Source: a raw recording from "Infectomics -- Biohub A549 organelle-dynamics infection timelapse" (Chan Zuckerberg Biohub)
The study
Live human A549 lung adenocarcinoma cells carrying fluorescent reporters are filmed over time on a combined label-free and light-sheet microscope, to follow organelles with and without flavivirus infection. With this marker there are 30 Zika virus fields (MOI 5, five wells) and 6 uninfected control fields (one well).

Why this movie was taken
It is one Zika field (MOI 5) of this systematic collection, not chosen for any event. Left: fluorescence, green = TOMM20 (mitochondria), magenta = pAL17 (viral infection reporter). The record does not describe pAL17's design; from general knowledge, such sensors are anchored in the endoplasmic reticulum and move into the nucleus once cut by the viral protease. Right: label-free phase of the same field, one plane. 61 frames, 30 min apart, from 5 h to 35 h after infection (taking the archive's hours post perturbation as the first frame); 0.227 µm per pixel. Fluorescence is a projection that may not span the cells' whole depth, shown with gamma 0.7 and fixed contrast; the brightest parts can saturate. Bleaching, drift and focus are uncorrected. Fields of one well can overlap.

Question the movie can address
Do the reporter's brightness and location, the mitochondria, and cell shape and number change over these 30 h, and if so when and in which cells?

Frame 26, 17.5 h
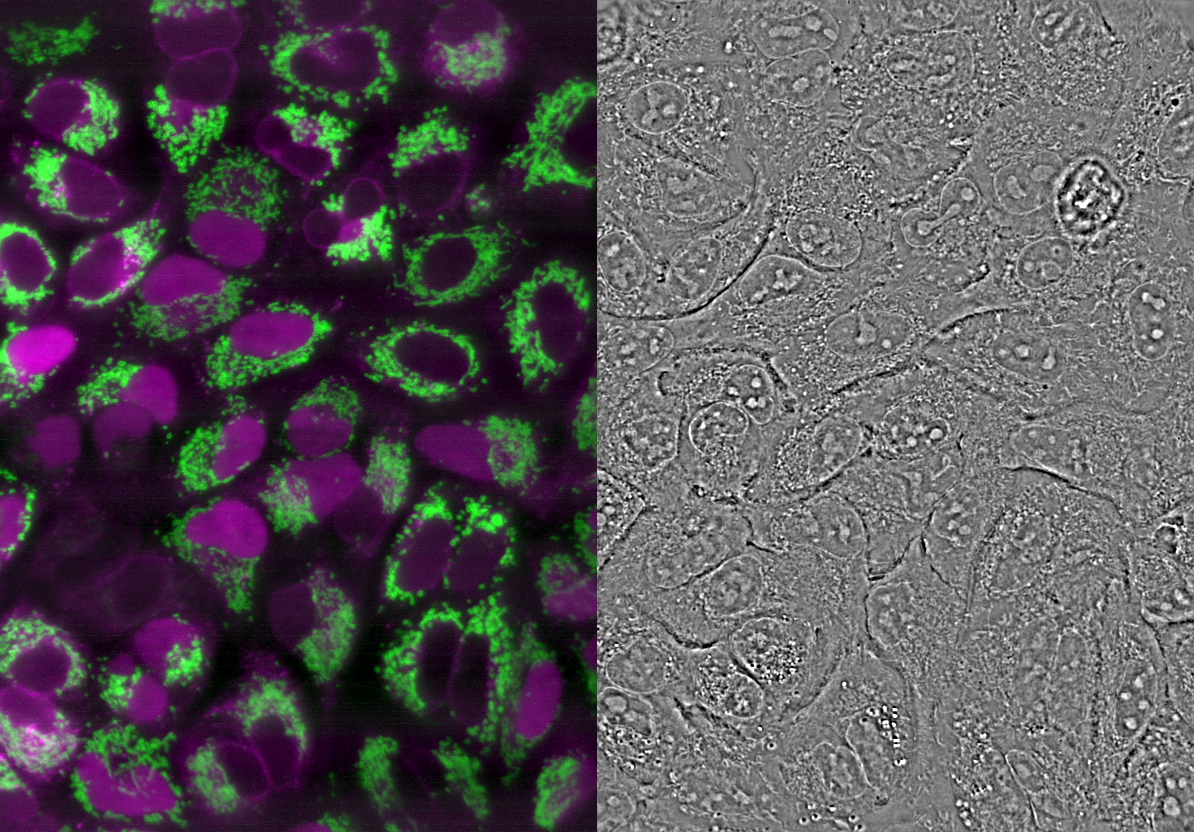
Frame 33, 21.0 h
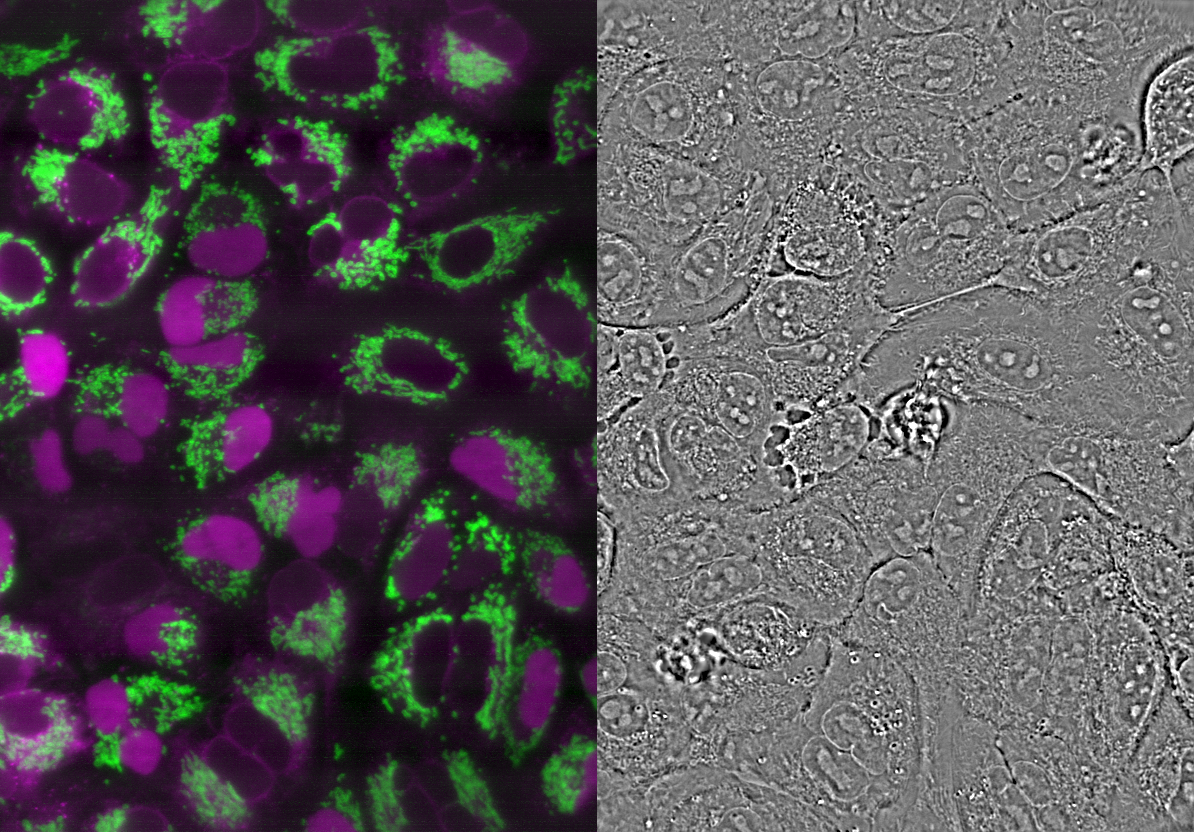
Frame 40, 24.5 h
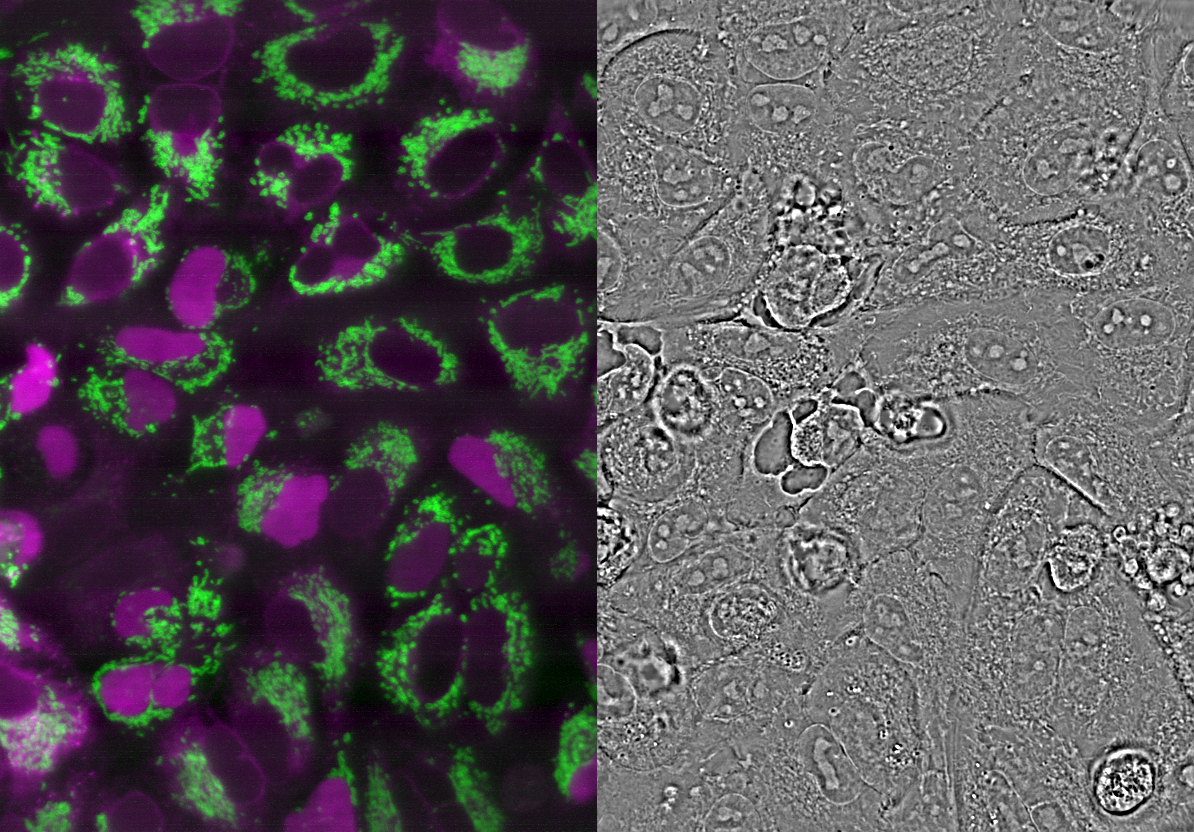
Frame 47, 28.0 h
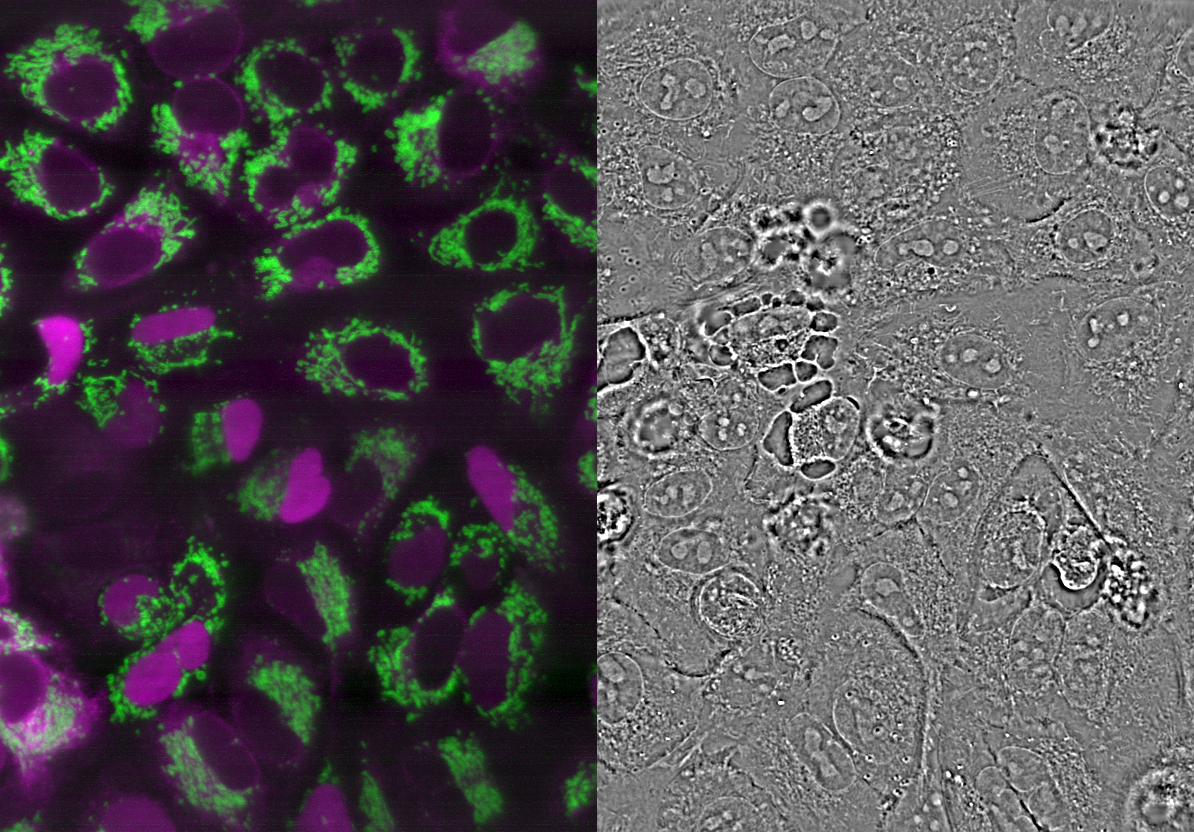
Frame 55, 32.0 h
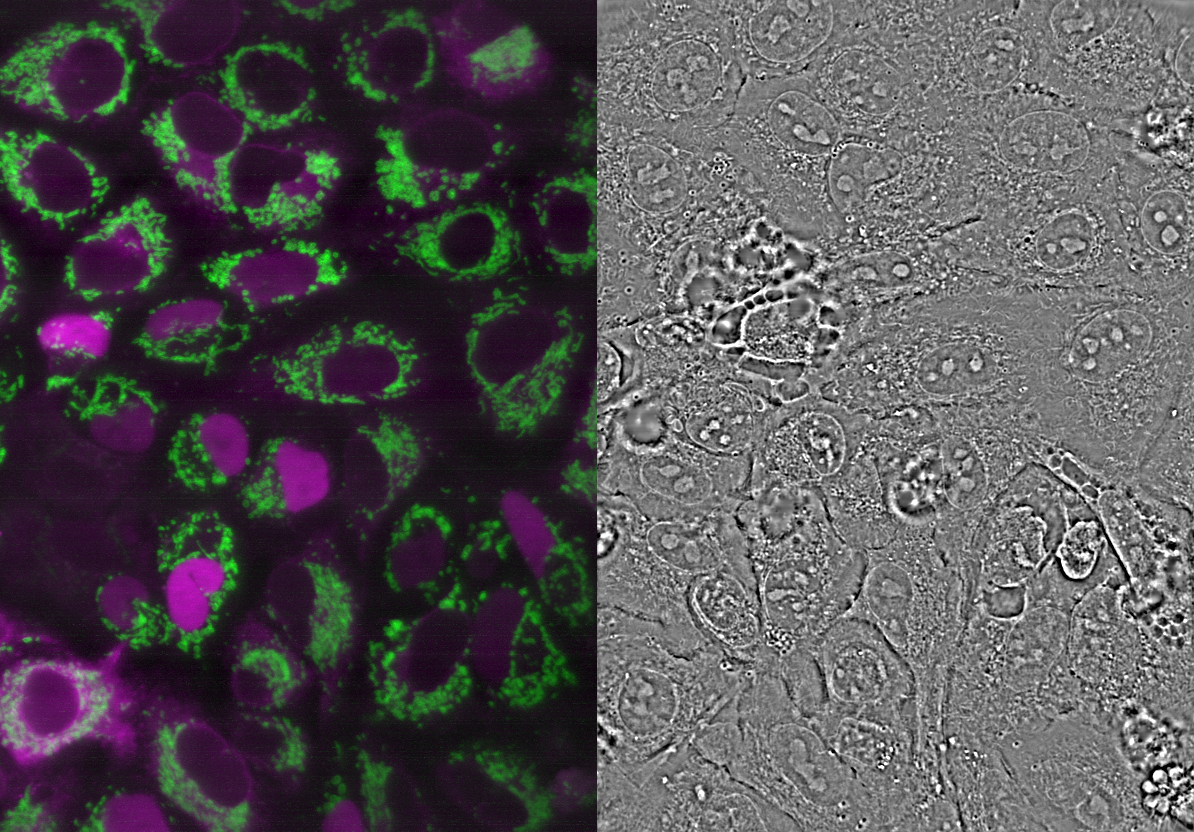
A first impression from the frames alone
Smooth peripheral pockets open in surviving cells soon after an adjacent cell dies, then regress. The frames show a central cell collapsing at 20.0 h and smooth pockets around its immediate neighbour by 20.5 to 21.0 h. After the upper central pair collapses, the cell directly beneath develops a pocket rim by 26.0 h, enlarging to about 30.5 h. Both survivors keep mitochondria and nuclear pAL17 while the pockets later shrink. My notes treated the pockets as injury internal to each cell; the timing and adjacency suggest a response to the neighbour's death. Inference: fluid trapped as a corpse detaches, junctional tension release, or signals from the dying cell could drive local blebbing. Infection of both cells is a competing explanation, and the left-edge cell had a vacuole-like rim by 21.0 h, before its neighbour's collapse at 22.0 h, so the order is not universal.

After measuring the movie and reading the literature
Smooth pockets open without a dying neighbour
In Zika-exposed lung cells, smooth pockets opened around cells, and in 9 of 11 scored cells no neighbour had visibly just died, so an adjacent death does not seem to be needed; in one cell the pockets were followed until they closed with the cell still alive.

What could not be tested comes first. No membrane or fluid marker exists, the phase is one plane, death scoring was unblinded, shuffled positions were used only in the main movie, and the controls showed no confirmed isolated death. Cause and compartment are therefore untested.

The pockets are real in 2 of 2 named cells. The central cell has none at 19.5 h and small smooth ones at 20.0 h; they fuse, persist for hours and are nearly gone by about 32 h. The cell beneath the upper pair repeats this from about 24.5-25.5 h, and regresses only partly by 35 h. Both keep mitochondria and nuclear reporter.

The proposed trigger is not supported. The first cell's pockets appear in the same frame as its neighbour's collapse, so order is unknown. Two of four main-movie onsets had a recent death about 19 um away, while 20-26% of all nuclei did; P = 0.23, which also cannot exclude a modest effect. In B3, 0 of 7 scored cells had a visible adjacent death first. Together, 9 of 11 onsets lacked one. A4 includes one corpse-adjacent case. Deaths outside the field or plane could be missed. Location is mixed evidence: the second cell has more pocket area away from the corpse in frames 43-52, but the central cell's detected area favours the corpse side after frame 32, because the detector missed its large far pockets.

In three closely viewed cells the body becomes compact and mitochondria form spikes between pockets. I infer retraction with fluid between tethers, at only 45%. Magenta is lower in pockets than around them in 19 of 22 and 11 of 15 readings, but only 3 of 15 reach open-medium level, and green is lower in only 9 of 22 and 9 of 15. The fluorescence projection mixes depths and can put glow from above or below into a pocket, so it settles neither gaps nor vacuoles. It cannot create the phase pockets, though a single plane may cut through roofed spaces.

Pockets occur in 4 of 4 Zika fields, weakly in B2, and not convincingly in 2 of 2 fields of one control well. This supports an association with the infected wells, not a viral cause. At least two B3 onsets followed a nearby division.

The nearest opened work, a review (PMC6971992), describes ER vacuoles ending in death. What remains possibly new is regression in a surviving cell, complete in one and partial in another. Extracellular dextran with a membrane dye would decide the compartment.

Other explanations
1. Neighbour's death triggers pockets (first reader). For: 2 of 4 main onsets lie about 19 um from a death in the preceding 2 h, and one A4 case. Against: 20-26% of all nuclei meet the same criterion, P(>=2) = 0.23 (hand-scored, four events, so too small to exclude an effect); 0 of 7 in B3. As a general cause about 10%; as one modifier about 25%. 2. Intracellular vacuoles (dilated ER or macropinosomes): smooth, rounded, fusing, with septa, most readings brighter than medium, Zika ER vacuoles are published. Against: peripheral rings around a compact body, closure in one surviving cell. About 40%. 3. Blebs: against, pockets are darker than cytoplasm while corpse blebs are bright in the same image. About 5%. 4. Focus, phase reconstruction or crowding artefact: against, persists across many frames with matching mitochondrial shape changes; crowded control lacks rims. About 3%. 5. Light, crowding, culture stress or recent division instead of virus (a different axis from geometry): not excluded; one control well only, and at least two B3 onsets at frames 24-25 lie near a division seen at frames 20-21. About 20%. 6. Pockets as a stage before the cell's own death: an upper-pair cell and apparently one B3 cell (frame 36) collapsed after pocketing; P1 and P3 did not by 35 h.

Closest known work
Nearest opened: PMC6971992 (review, passages), which summarises Monel 2017: ER-derived vacuoles by time-lapse and EM in Zika infection, ending in death. Same: Zika, vacuole-like spaces in live cells. Differs: intracellular ER origin and death; here origin is unknown and one cell closed its pockets alive. Monel 2017 (PMC5470047) could not be opened. PMC7508361 (opened): paraptosis-like vacuolization in infected human myoblasts at 48 h; different cell type, no reversal described in the passages read. PMC9431523 (opened): Zika in A549 by impedance, decline from about 24 h with rounding, later detachment; bulk measurement, no single-cell pockets. Abstracts only: PMC11581322 (transient vacuolization after BK polyomavirus), PMC9267113 (macropinosome vacuoles in drug-treated A549), PMC8590049 (dying cells signal survival to neighbours). What may be left as new: pocket rings that regress in a surviving A549 cell, fully in one and partly in another.

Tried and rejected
A dark-blob detector caught corpses and granules and missed big pockets. A closed-rim detector with a strict texture limit (a check printed counts) failed on visible pockets; loosened it follows P1 and P3 roughly but drops merged pockets and fires in corpses, so its near/far result for P1 is unreliable. Hand-placed intensities ignored display scaling and are discarded. An apparent death in control A2_0002 at frame 42 was a division with blebbing daughters, so controls cannot test neighbour death without infection. Grey level of pocket against medium is uninformative because the phase image is high-pass filtered. Reporter rank at onset ranged from percentile 0 to 98, giving no consistent excess; some B3 coordinates are approximate. Earlier wording that pocket interiors hold little fluorescence was withdrawn after recounting checks.

